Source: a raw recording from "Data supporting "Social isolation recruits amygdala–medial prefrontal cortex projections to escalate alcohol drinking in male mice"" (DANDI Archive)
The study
The authors image neurons of the basolateral amygdala or medial prefrontal cortex in male mice, before or during social isolation, in a drinking task and a resident-intruder task, and ask how isolation and the amygdala-prefrontal pathway affect alcohol drinking and neural responses to alcohol and social contact.

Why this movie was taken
It is one recording of many, not chosen for what it shows. Male C57BL/6J mouse M2-1 (P198), before isolation, moves freely in its home cage with an unfamiliar juvenile, added about 80 s before the clip and present throughout. Contact times are not stored and behaviour is not shown. Prelimbic cortex is imaged by one-photon miniscope through a GRIN lens; GCaMP7f (hSyn promoter) brightens when a neuron is active. Amygdala neurons were given Chrimson for red-light stimulation, but this is a no-stimulation day. Left: background-filtered fluorescence, fixed contrast. Right: rise above each pixel's 25th percentile in this clip, a difference and not dF/F, so steady signal is removed. Each of 200 frames averages 3 raw frames (about 0.3 s); the clip spans 0 to 59.7 s. Motion and bleaching are uncorrected; scale is not recorded; the view may be rotated or mirrored.

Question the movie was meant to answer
How does activity of prelimbic neurons vary, in which places and when, while a group-housed-stage (pre-isolation) male is with a juvenile and no stimulation is given?

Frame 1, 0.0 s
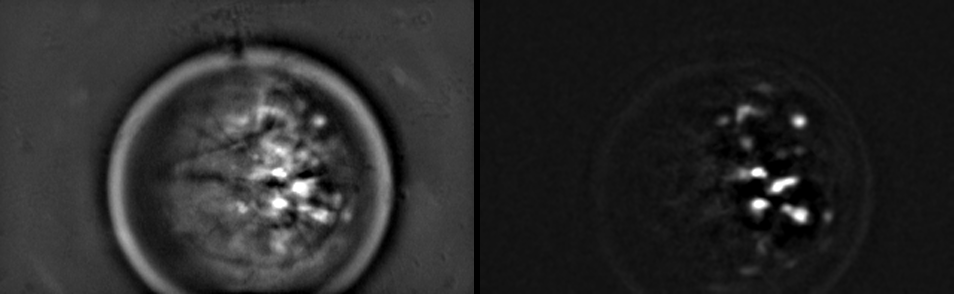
The prelimbic cortex is a mixed network of excitatory pyramidal cells and local inhibitory interneurons, and it receives input from the basolateral amygdala, among other regions. When one of these neurons fires, calcium enters through voltage-gated channels and binds GCaMP7f, so the cell brightens within a fraction of a second and fades more slowly as calcium is pumped out. The hSyn promoter labels neurons in general, so brightness alone cannot separate the two classes. In other work, sparse, shifting subsets of prefrontal neurons respond during social approach and contact. Here the amygdala inputs are not driven by light, so the recording probes the network's own activity while a group-housed male shares his cage with a juvenile.

The network is already active as the clip opens. Four or five compact sources, probably somata or close pairs of them, stand well above their own low-activity level in one cluster, with a separate round cell and several weaker ones nearby. The opposite side of the lens field is nearly silent, perhaps because fewer cells there are labelled or in focus; dark branching lines there are probably blood vessels. The elongated signals may be overlapping neighbours or processes. One frame cannot link this firing to contact with the juvenile.

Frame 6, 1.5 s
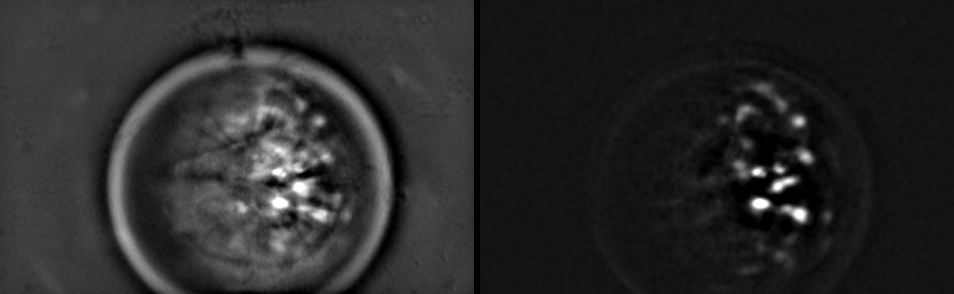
The prelimbic network is recruiting more neurons while those already active stay active. A cell between the round cell and the main cluster climbs first, from about 0.3 s, and rises over roughly a second. A small cell beside the elongated source follows from about 0.9 s, and another at the cluster's edge from about 1.2 s, while a curved band at the far margin brightens over the same period. The neighbouring cells hold their positions, so tissue movement is an unlikely cause.

A single spike would drive GCaMP7f to its peak much faster, so the slow climb of the first cell probably reflects a train of spikes adding calcium. The brightest cluster cells already diverge: two gain during the first second, so they must still be firing, while the elongated source and the cell on the cluster's inner side begin to ease, and the round cell loses about a fifth of its signal. Clipped contrast hides part of this. The staggered onsets argue against one synchronous volley and suggest that these cells receive different inputs or reach threshold at different times. Whether the juvenile drives this is unknown.

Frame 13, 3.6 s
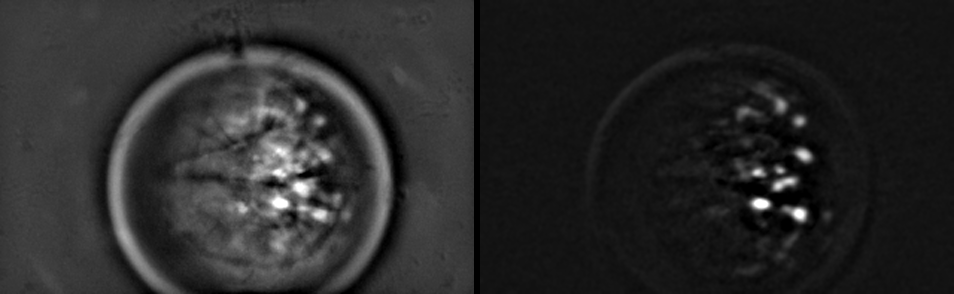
The prelimbic network is shifting from recruitment to turnover: a few neurons gain activity while several others wind down. The cell between the round cell and the main cluster holds level until about 2.1 s, then light at this site steps up by 2.4 s and stays bright. The added light is centred about half a soma width to the inner side, so a second soma pressed against the first has probably started firing, rather than the first cell bursting again. A compact source at one end of the curved marginal band brightens over the same period and then eases back slightly, while the rest of the band fades. That makes this source more likely a separate soma than part of one long structure.

The round cell, the small cell beside the elongated source and the weak group at the cluster's inner edge decline gradually, as expected if firing slows and calcium is cleared. The brightest cluster cells persist, so the decline is not network-wide. Faint streaks and a brighter lens rim from about 3.0 s suggest slight tissue movement, so the smallest late changes are uncertain.

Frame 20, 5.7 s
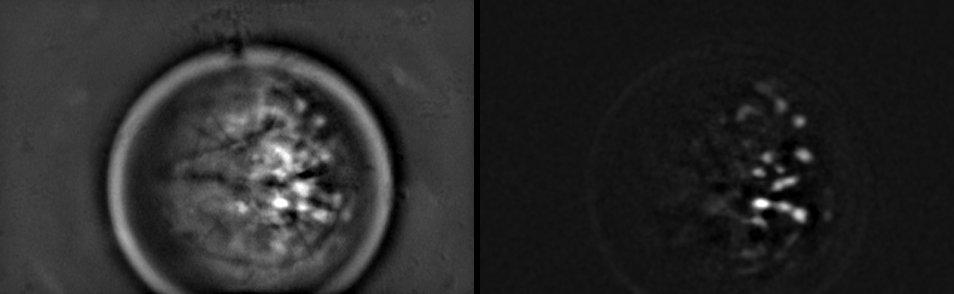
The prelimbic network continues to turn over, with different cells becoming active as the earlier group winds down. A cell just beyond the two small cells near the elongated source, barely detectable at 4.2 s, is clear by 4.8 s and then holds roughly level, as expected if a short burst is followed by continued spiking. Two others climb more slowly from about 4.8 s: one bridging the two brightest cluster sources, and one beside the brightest cell. Their gradual rise probably reflects calcium building up over repeated spikes.

The two cells between the round cell and the cluster now fade along with the round cell, the elongated source and the marginal band. The fall is far slower than the roughly 0.1 s half-decay of GCaMP7f in cerebellar boutons after brief stimulation (PMC12045362). Firing may be tapering, but slow clearance of calcium built up by earlier heavy firing could look the same. Opposite changes in close neighbours argue against a shared movement or focus artefact, and the lens rim signal is weakening. Local inhibition could contribute to this exchange, but so could changing inputs.

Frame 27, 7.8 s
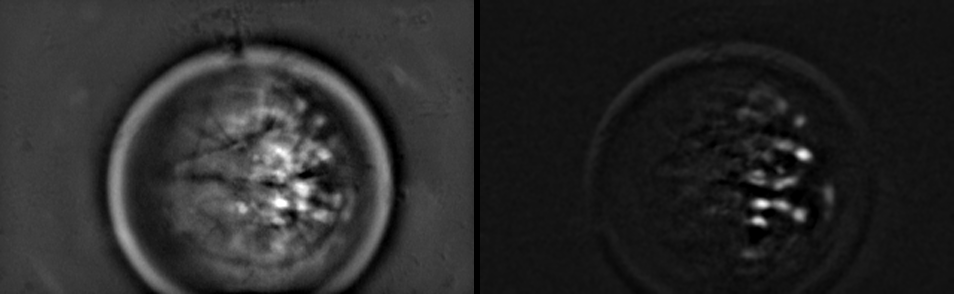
The prelimbic network starts another round of local recruitment, and an earlier participant fires again. The two cells between the round cell and the cluster keep fading to about 6.6 s; then this site brightens sharply by 7.2 s and peaks near 7.5 s, mostly through the inner of the two, probably from a new burst of spikes. A neighbour beside them appears first, at 6.6 s, so they may share input, though onsets this close do not show that one drives the other. The source beneath the brightest cluster cell also strengthens, while that brightest cell eases slightly and the round cell dims.

A broad, soft-edged source near these cells emerges by 6.3 s and fades by 7.8 s; it is probably a briefly active soma below focus. From 7.2 s, streaks and a brighter lens rim indicate tissue movement, but the shift is less than a tenth of a soma's width. The strong rebound and the elongated signal growing near the lens edge are both larger than such a shift would produce, so both are probably real activity, and the dimming of the small cells simply continues their earlier fade.

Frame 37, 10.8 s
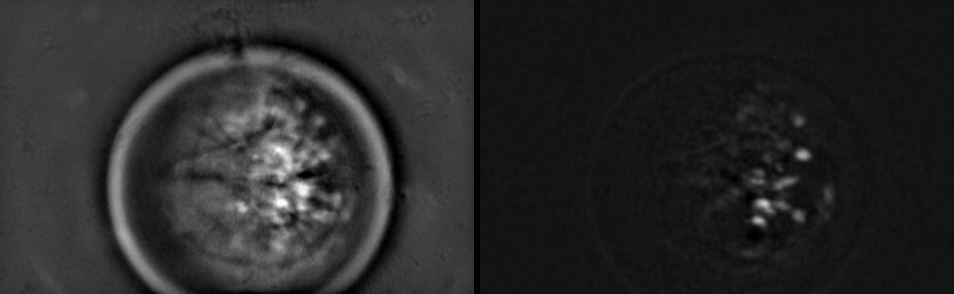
The prelimbic network is quieting, with most active neurons losing calcium gradually while a few hold on. The pair that rebounded near 7.5 s stays the brightest of its group but has lost about two-fifths of its signal, so whether it is still spiking is unclear. Its neighbour, which came on first, has lost about two-thirds and is almost gone by 10.8 s. Shared input, if they had it, therefore did not give them the same time course. The small cells beside the elongated source, the two outer cluster cells and the source beneath the brightest cluster cell also dim; this slow, staggered decline argues against a sudden network-wide shutdown, and either tapering spikes or slow calcium clearance could set its pace.

One gain opposes the trend: a small source flanking the brightest cluster cell appears by 9.9 s and persists, probably a neighbouring soma becoming active. The rebounded pair and the source near the lens edge remain when the rim signal nearly vanishes at 8.4 and 10.8 s, which strengthens the case for real activity there. A thin diagonal line at 9.9 to 10.2 s is more likely a displaced vessel edge than a firing process.

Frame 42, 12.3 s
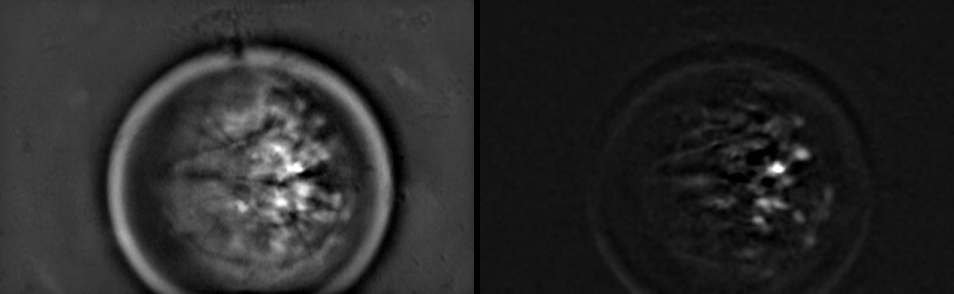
One prelimbic neuron enters a second bout of firing, interrupting the quieting of the network. It is the small cell beside the elongated source that came on near 0.9 s and had faded to almost nothing: the new light has the same centre and outline. It is barely detectable at 10.8 s, clear by 11.1 s and climbs to become the brightest by 12.3 s. A rise lasting more than a second probably reflects sustained spiking that adds calcium faster than the cell clears it. By 12.0 s light also grows on its inner side, probably an adjoining soma starting to fire. The rebounded pair stays bright nearby, while the main cluster cells dim, so this is not a network-wide volley. The return of a neuron after some ten seconds means that the network is reusing members rather than only adding new ones.

Tissue movement grows from 11.4 s, with streaks, dark patches and a stronger rim, and could reflect the mouse moving. The neuron's onset precedes most of it, and the shift is less than a tenth of a soma's width, so movement cannot explain the gain. The dark patches should not be read as inhibition.

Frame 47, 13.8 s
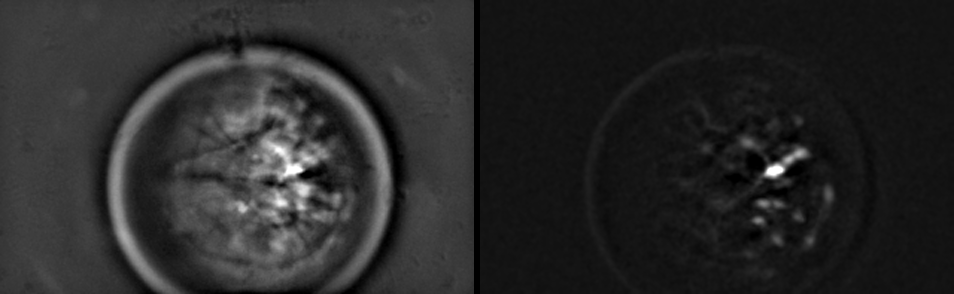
A tight group of prelimbic neurons is now active together: the strongly firing neuron, an adjoining soma on its inner side and cells toward the rebounded pair. The strong neuron peaks near 12.6 s and begins to ease, while the adjoining soma, silent at 11.1 s, climbs to nearly the same level by 13.5 s; what looks like one widening source is therefore probably two cells. The gap between the strong neuron and the rebounded pair brightens from about 12.6 s and is a distinct source by 12.9 to 13.2 s, probably another soma, and the inner member of the rebounded pair gains as well at 12.3 to 12.6 s. The main cluster stays weak, so the activity remains local, and onsets within about a second of each other could reflect shared input.

The streaks fade by 13.8 s while this group persists, which strengthens the case for real firing. Weaker sources come on along the lens margin, and the source near the lens edge gains by 13.8 s. A new source across the dark patch appears by 13.8 s and is probably a soma. The thin line from the strong neuron, possibly a dendrite, remains uncertain.

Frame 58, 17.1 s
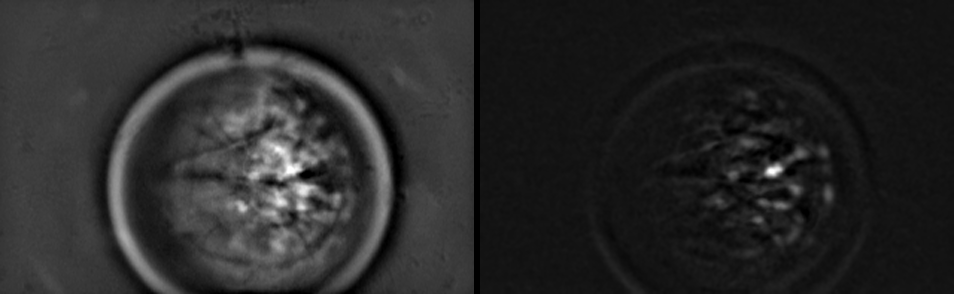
The bout passes from the strongly firing neuron to the soma beside it, while several other cells come on. The outer neuron loses about a third of its signal between 13.8 and 16.8 s. The inner one stays nearly level for the whole time, which without continued spiking would be hard to explain, so it is probably still firing. Their joined light looks like one steady source. The gap source fades from about 14 s and the rebounded pair more slowly, so neither simply copies the strong light. The small cells on the other side dim until 16.5 s, while the source near the lens margin persists.

Between 16.2 and 17.1 s four well-separated sources brighten nearly together: one in the bridge between the former brightest cluster cells, where a cell came on near 4.8 s, one beyond the elongated source, one at the cluster's inner edge and one near the lens margin. They gain more than a shift of under a tenth of a soma's width would produce, so this is probably a small recruitment. Streaks and a doubled rim at 17.1 s do mean that fainter spots may be movement. The dark patch largely clears by 15.0 s although its bright neighbours persist, so tissue displacement explains it best; the source across it outlasts the patch, which supports a real soma. The thin line disappears, weakening the dendrite reading.

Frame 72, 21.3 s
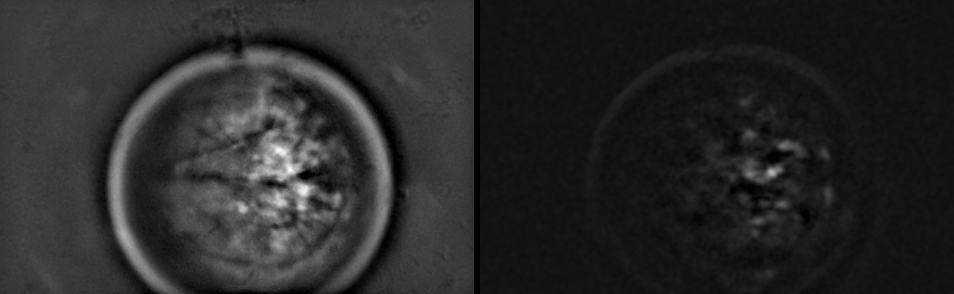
The two neurons that dominated the bout both wind down, and activity passes to sources around them. The outer one fades faster than the inner, so their two lobes separate more clearly and behave as two somata. A fall this slow could be tapering spikes or slow calcium clearance. Three of the four cells recruited near 17 s remain visible to 20 s or later and fade gradually, so most of that recruitment outlives the streaks that came with it; the fainter spots largely disappear.

A second small recruitment comes at 20.4 to 21.3 s. A curved source flanking the strong neurons brightens in the same place and outline as the neighbour that came on at 6.6 s, so it is probably that cell firing again. Others come on at the far end of the diagonal signal and, by 21.3 s, on the far side of the cluster. They persist as the streaks vanish, and their gains do not depend on the small tissue shift, so new firing is likely. The dark patches between them could still reflect the shift.

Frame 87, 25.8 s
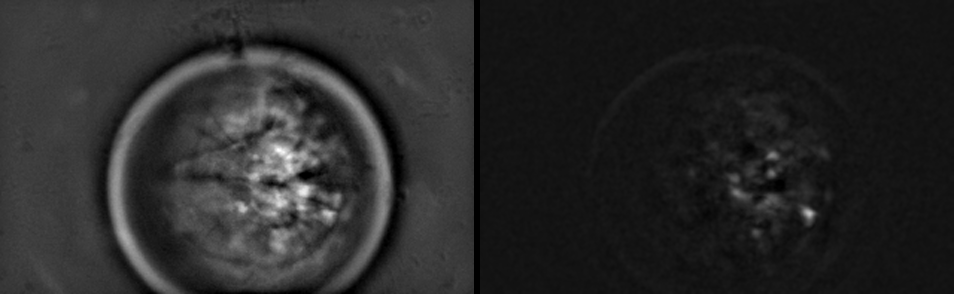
Firing moves to a new set of prelimbic neurons around the two that had been strongest. A compact source beside the dark vessel is present by 21.9 s; an elongated one just beyond it takes over by 23.1 s, strengthens until about 24 s and then eases. A small round neighbour joins it by 24.6 s and holds; it lies where a cell at the cluster's inner edge came on near 17 s, so the same neuron is probably active again. The fastest gain comes last: a cell near the lens margin, absent at 24.3 s, appears by 25.2 s and is the brightest by 25.8 s, as expected for a burst. It also brightens before baseline subtraction, while the rim signal weakens, so real firing is likely. It emerges where a dark patch had been, which could mean that the cell was quieter than its own baseline, or that tissue shifted back.

The two former leaders fade at different rates, as separate somata would. The curved source fades steadily over several seconds and does not follow the rim signal, so its decline is probably falling calcium. A compact source near its inner end emerges by 23.4 s and persists.

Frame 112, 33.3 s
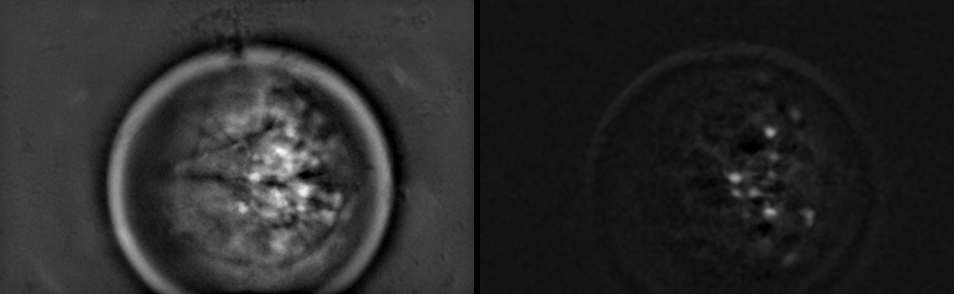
The prelimbic network hands activity from one neuron to the next, so several cells come on in sequence rather than together. The cell near the lens margin stays strong to about 27.0 s, then fades over some 6 s, through tapering firing or slow calcium clearance. A source at one end of the central elongated signal is distinct by 27.0 s, is the brightest centrally at 28.2 s and then declines. Two more cells follow: one on the far side of the cluster, absent at 29.4 s but strong by 30.9 s, and one beside the elongated signal, weak at 30.6 s and bright by 31.5 s. The second is the small round neighbour of 24.6 s firing again. Both fade only slowly afterwards.

Briefer sources come and go around them, probably short bursts. The last source, beyond the elongated signal, rises from about 32.7 s and is strong by 33.3 s. It has the centre and outline of the small source that came on at 9.9 s beside the then brightest cell, and its gain does not depend on the tissue shift, so the same neuron is probably active again. The large dark patch returns with the rim, so it probably reflects tissue shift rather than inhibition.

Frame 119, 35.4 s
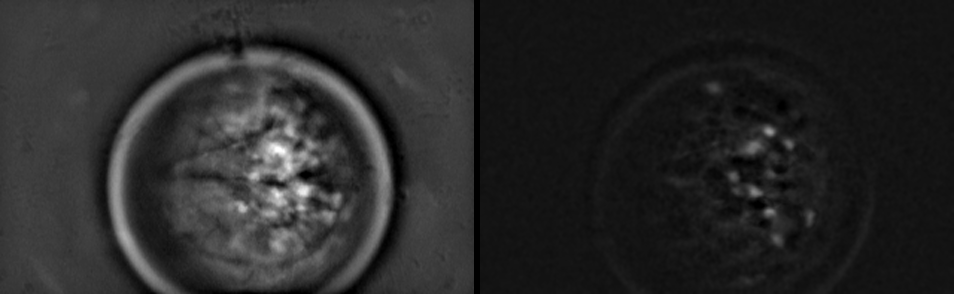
The prelimbic network recruits a new group of neurons while several that were firing wind down. A cell flanking the uppermost bright cell and a separate soft source near the lens margin both appear by 34.8 s and strengthen by 35.1 s. A broader source on the bright cell's other side emerges at 35.1 s and is strong by 35.4 s, as expected for a burst; its width suggests neighbouring somata or one below focus. Onsets this close could reflect shared input, but they are not simultaneous, and no contact with the juvenile can be tied to them.

Meanwhile, the strongest source on the cluster's inner side fades steadily, as its spiking tapers or its calcium clears, and its neighbour gains slightly. The rim signal is weak at 35.1 s, and the broad source also brightens before baseline subtraction, so real firing is likely. The large dark patch had covered the same spot and clears with the rim by 34.2 s, before that source rises, supporting tissue shift. A source at the far lower edge begins at 35.1 s and gains by 35.4 s, by more than the shift would produce, so it is probably another recruited cell.

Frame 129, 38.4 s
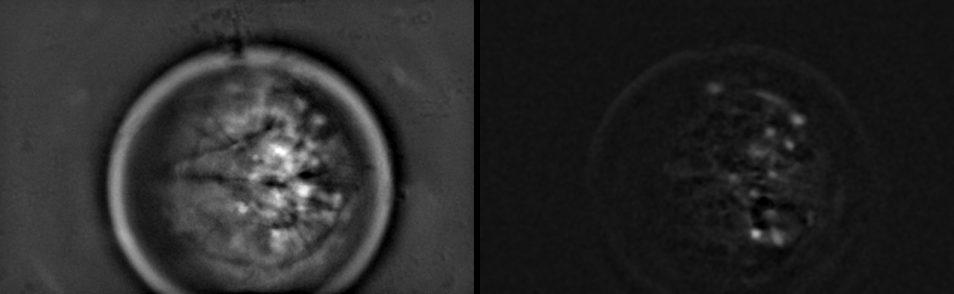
The prelimbic network turns over again, with two neurons becoming active as the group recruited near 35 s winds down. The first lies beside the lower cluster source: it is absent at 36.3 s, faint at 36.9 s, clear by 37.5 s and the brightest by 38.4 s, so it is probably adding calcium through repeated spikes. That neighbouring source strengthens to about 36.3 s and then fades, so the pair do not fire in step. The second emerges at 37.5 s and brightens quickly by 38.4 s at the outer end of a curved marginal band. It sits exactly where the round cell was at the start of the clip, so that neuron, silent for about 20 s, is probably firing again.

The broad source fades after 36.3 s, while the cells flanking it ease later, so each follows its own time course.

Both new cells appear while the rim signal is weak, and their gains survive allowance for the tissue shift, favouring real activity, although the thin band itself sharpens as the rim returns and may partly reflect that shift. The dark patch deepening beside the lower cell could reflect displacement, filtering or reduced firing.

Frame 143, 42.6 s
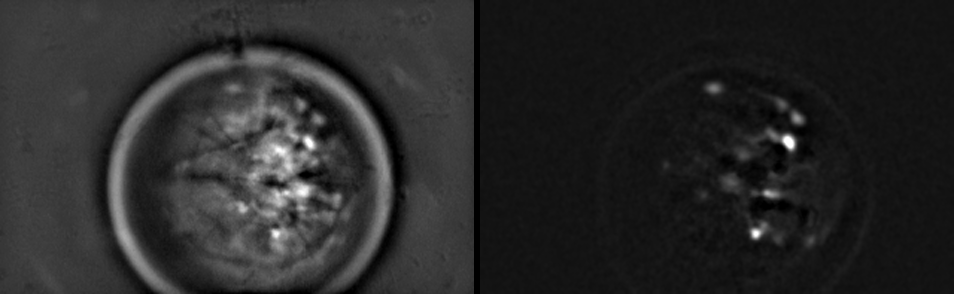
One prelimbic neuron enters a strong bout of firing while activity builds gradually in several cells around it. The neuron is the flanking cell recruited near 35 s, and lies just inside the round cell that became active again. It is weak at 39.0 s, bright by 40.5 s and the brightest source by 42.0 s. A climb of about 3 s probably reflects spikes adding calcium faster than the cell clears it, and it also brightens before baseline subtraction. The round cell holds fairly steady, and a second source on the marginal band emerges from 41.1 s, at the site of the band's compact soma early in the clip, so another opening participant has probably returned.

A round source beyond the band's other end strengthens to about 41.4 s and persists. The lower cluster cell stays bright while its neighbour fades, so they still do not fire in step. A soft central source, probably below focus, appears by 39.0 s and lasts. The elongated source beside the dark vessel rises between 41.1 and 42.0 s. It gains about four times as much as the tissue shift would produce, so a cell is probably firing there, although the dark band next to it also widens.

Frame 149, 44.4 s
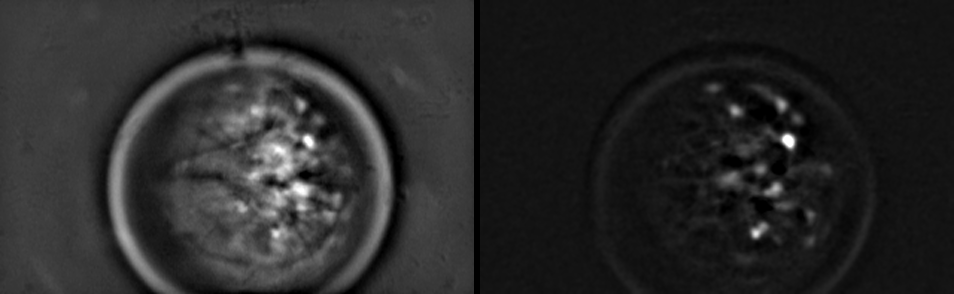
The strongly firing prelimbic neuron sustains its bout while a new cell becomes active nearby. The neuron stays level as the brightest source, so it is probably still spiking, although clipped contrast hides changes in its rate. The new cell lies between the marginal band and the round source beyond its end. It is faint at 43.2 s, distinct by 43.5 s and climbs to 44.4 s, probably as repeated spikes add calcium. Its onset precedes the stronger rim signal, favouring real firing. The round source fades steadily over the same period, so the two do not fire in step.

From 43.8 s, streaks and the rim indicate a tissue shift. The round cell at the end of the band dims while the band's own compact source strengthens, and this exchange is larger than the shift would produce, so they are probably two cells with separate firing. At the dark vessel, the elongated source fades while a second source about a soma's width away rises from 44.1 s. The newcomer lies on the elongated source that opened the clip, so its change of shape is better explained by one cell giving way to another than by vessel displacement. The cell near the lens margin also begins to return. The central source emerging at 43.8 s is uncertain, and the dark patches should not be read as inhibition.

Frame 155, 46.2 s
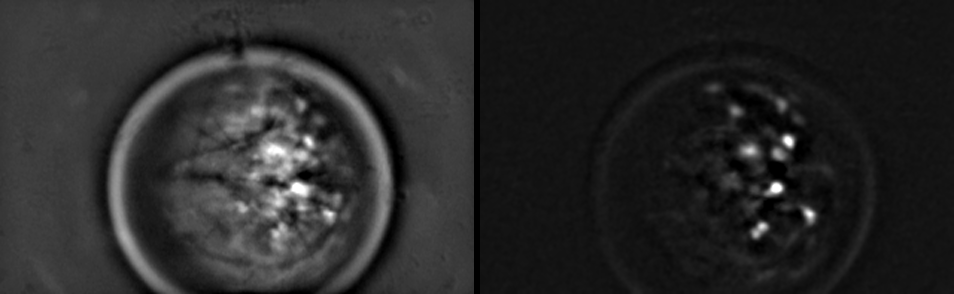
The prelimbic network recruits several neurons at separate sites while the strongly firing neuron holds and then eases slightly. A source just beneath that neuron is barely visible at 44.7 s, clear by 45.3 s and still climbing at 46.2 s. A broad central source builds over the same period and gains a bright core, at the place where a broad source rose near 35 s. The cell near the lens margin that burst near 25.5 s also fires again. Rises lasting more than a second probably reflect repeated spikes adding calcium. Their overlapping onsets could come from shared input, but no contact with the juvenile can be tied to them.

At the dark vessel, the second source grows into a compact bright core by 45.3 s and holds it, though the display is clipped. It also brightens before baseline subtraction while the streaks fade, and the earlier elongated source beside it keeps dimming, so a separate soma is probably firing, at the site of the elongated source that opened the clip.

The soft central sources present at 44.4 s and the marginal band's sources fade, so the gain is not network-wide. The dark patch beside the new cell persists over the cell that led near 12 s. It cannot be read as inhibition, because filtering around bright neighbours could also produce it.

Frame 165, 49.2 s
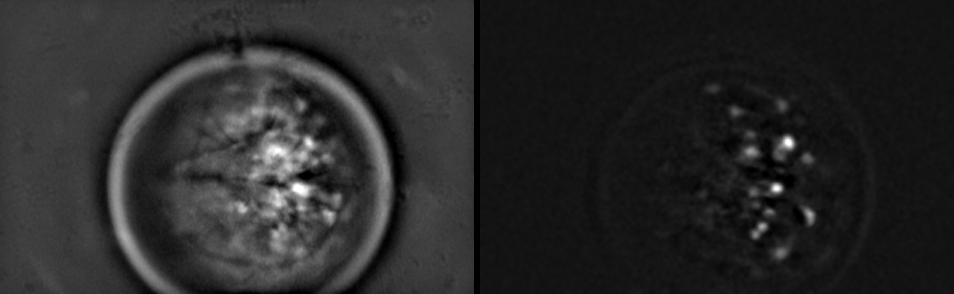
The prelimbic network turns over again, with a few cells joining as most of those recruited near 45 s wind down. A source beyond the lower pair appears by 48.3 s and strengthens through 49.2 s. A cell between the strongly firing neuron and the lens margin follows, faint at 48.6 s and distinct by 49.2 s, where the outer of the two cells beside the round cell fired at the start. A small source between the pair and the bright core also emerges from 48.3 s, matching the cell that came on at 9.9 and 33 s. All strengthen as the rim signal weakens, so spiking is more likely than movement.

The strongly firing neuron loses about a third of its signal by 48.3 s. Its light then regains part of this by 49.2 s, but the gain is centred on a neighbour active at 6.6 and 21 s, so that cell has probably joined while the strong neuron declines. The source beneath it, the pair, the broad central source and the cell near the lens margin also ease; the last narrows to a crescent beside a dark patch, where displacement may contribute. The dark patch over the cell that led near 12 s clears by 49.2 s, through tissue shift, less filtering from dimming neighbours, or renewed activity of that cell.

